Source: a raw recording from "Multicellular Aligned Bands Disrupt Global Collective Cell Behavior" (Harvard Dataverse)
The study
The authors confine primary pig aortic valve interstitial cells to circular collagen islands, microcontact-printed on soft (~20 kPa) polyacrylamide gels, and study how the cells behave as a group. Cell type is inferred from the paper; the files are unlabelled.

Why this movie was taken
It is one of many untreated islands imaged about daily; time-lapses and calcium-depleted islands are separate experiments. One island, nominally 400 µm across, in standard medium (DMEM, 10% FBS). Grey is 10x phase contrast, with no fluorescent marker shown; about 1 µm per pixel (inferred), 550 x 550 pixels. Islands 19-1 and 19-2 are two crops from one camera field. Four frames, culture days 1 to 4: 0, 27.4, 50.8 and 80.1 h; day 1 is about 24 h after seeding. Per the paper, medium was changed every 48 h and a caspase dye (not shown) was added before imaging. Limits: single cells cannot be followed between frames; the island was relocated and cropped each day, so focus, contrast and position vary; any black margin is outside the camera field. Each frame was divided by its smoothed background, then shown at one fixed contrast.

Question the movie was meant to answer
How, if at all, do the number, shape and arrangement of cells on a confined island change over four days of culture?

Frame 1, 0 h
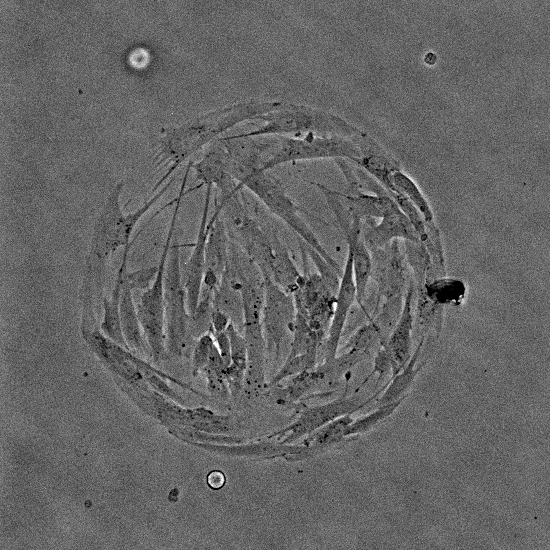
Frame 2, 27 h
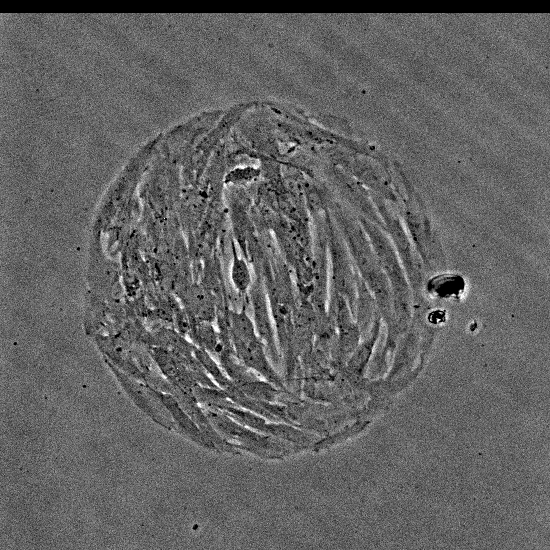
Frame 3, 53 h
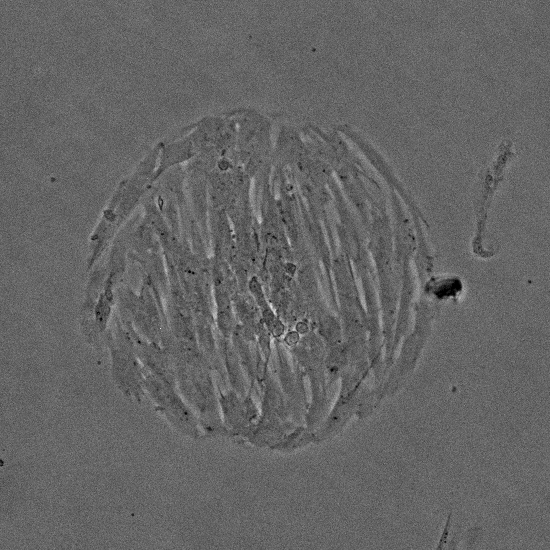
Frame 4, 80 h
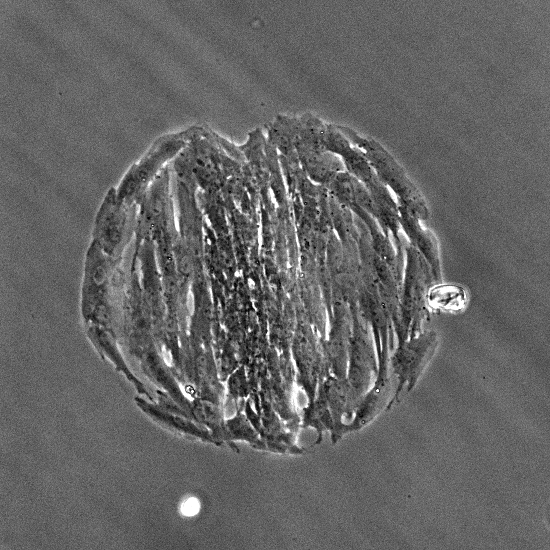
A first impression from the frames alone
A dense, granular central band forms along the spindle axis. Seen: at 80 h the middle of the disc is packed with fine dark granules and short bright slits, while the flanks in the same exposure are smoother and single spindles are easier to trace. The band is elongated along the cell axis rather than being a round central mound. Inference: cells may be stacking into a second layer along the line of greatest spindle length, or loading vesicles, or depositing matrix there. An aligned ridge would resemble an early cord or tissue-like condensation. Sharper focus increases the texture but should affect the flanks equally.

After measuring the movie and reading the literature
Crowded, grainy band along the cells' shared axis
After four days on small round patches, all four islands of heart-valve cells examined had more dark grains along the direction the cells point than to either side, most likely within the dense aligned band that the source paper is named for.

What cannot be tested comes first. These files hold phase contrast only, so cell number, height, vesicles, dying cells and matrix in the band are unmeasured, and the source paper could not be opened.

What is seen is solid. On day 4 the valve cells fill the island and nearly all point one way. Through the middle, along that direction, runs a strip packed with small dark grains and short bright gaps, where single cells are hard to trace. Leaving out the core and comparing at equal distance from the centre, grains are 2.11 times denser toward the poles than toward the sides (CI 1.55-2.97), fine texture 1.33 times (CI 1.19-1.51), and both ends share in it. The first reader's band is real.

Grains favour the cell axis in 4 of 4 islands on day 4 (2.11, 2.00, 1.70, 2.53, every interval above 1), and texture in 3 of 4; island 7-1 fails (0.91). The axes differ by island (77, 81, 127, 21 deg). Against a pure band, the core holds more grains than the poles in all four, twice as many in 15-1, so a central peak sits on the band. On days 2 and 3 the same test is not significant in any island (0 of 8), but grains are few and image contrast differs, so the time of onset is uncertain. The main island has a grainy core on day 3.

Focus does not explain it all. Debris flips from dark to bright in frame 4, and a blur of one to one and a half pixels would mimic the flanks. Yet grains are equally sharp in band and flank in 3 of 4 islands; in 3-1 they are shallower in the flanks, so focus may help there. Background division removes broad shading, not fine axis-aligned grain.

The cause is inference. Crowding of narrow cells along the axis is simplest, and the paper is titled for multicellular aligned bands. Polar gaps in three of four islands would fit tension along the band. Grains might also be vesicles or debris from dying cells: the same laboratory recounts apoptosis in the middle of flat valve-cell aggregates. A second layer stays open. The nearest opened work, on myoblast sheets, has perpendicular layers starting at defects, which is not seen here.

Verdict: a real feature in these four untreated islands, most likely the paper's own aligned band. Only the grain enrichment along the axis may be unreported, and I could not check. A z-stack with nuclear and caspase or lysosome labels would decide.

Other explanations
Not exclusive of each other.
1. Second layer along the axis (about 30%). For: outlines are hard to trace in the band; in 3-1 frame 4 the centre is sharp and flank granules are shallower (49 to 116 against 27 to 128), as a height difference or gel tilt would give. Against: granule profiles in band and flank are alike in 3 of 4 islands (19-1, 7-1, 15-1); no crossed layer is seen. Needs a z-stack; cannot be run. Mean grey is uninformative because of background division (band 101.5, flank 100.1).
2. Vesicles, lipid, apoptotic bodies or settled debris supply the grains (about 40% as a contributor). For: round dark granules are 1.7-2.5x richer along the axis at matched radius and richest in the core. Needs caspase or lysosome label; not in the files.
3. Matrix deposition (about 15%): no evidence either way.
4. Focus or contrast as full cause (about 5%). For: blurring by about 1-1.5 px takes the band's finest texture to flank level, and in 3-1 focus may contribute. Against: equal granule sharpness in 3 of 4 islands, both flanks lower, and the band follows four different cell axes. It does affect the onset.
5. Processing: background division and fixed contrast act on broad shading and cannot easily make fine axis-aligned grain; bright clipping (0.5% of frame 4) touches slits, not dark granules. These are single frames, so no averaging or projection is involved as far as the metadata say.
6. Early mineral (under 5%): no stain.

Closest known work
Nearest by content: PMC10334361 (source paper; not opened; record read): same cells, islands and aligned bands; granules unchecked.
Nearest actually opened: PMC10019763 (passages read), Crisscross multilayering of cell sheets: spindle-shaped C2C12 myoblasts bilayer at stationary +1/2 defects, layers perpendicular, mediated by secreted matrix. Same: aligned spindle cells going beyond a monolayer. Differs: here the zone lies along the axis through mid-disc, and no second layer is shown.
PMC10778193 (passages read): same laboratory; recounts apoptosis in the middle of flat aortic valve cell aggregates, followed by calcification. Same cell type; differs in having no band. Supports the dying-cell rival.
PMC8478414 (search abstract only): confined embryonic fibroblasts become compact and align radially at the edge.
PMC13274700 (search abstract only): detached fibroblast sheets contract most along the director.
Left as possibly new: only the axis-aligned granule enrichment measured here, if the paper does not mention it.

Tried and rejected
Unclipped texture maps gave no clean band; a check's along-axis texture also failed in 7-1 (0.88). A first granule threshold failed in 7-1 because the crop margin inflated noise; redone in a check. The segmentation of 7-1 frame 2 failed and was replaced by a hand-set circle. The strip test shares the core between orientations and overstated the day-3 band; replaced as the deciding test by the matched-radius one. Mean grey as thickness was rejected. My earlier claim that a weaker band already exists on day 3 is withdrawn: it is a core cluster, not a shown band. Block-bootstrap intervals cover spatial scatter within an island, not variation between experiments.

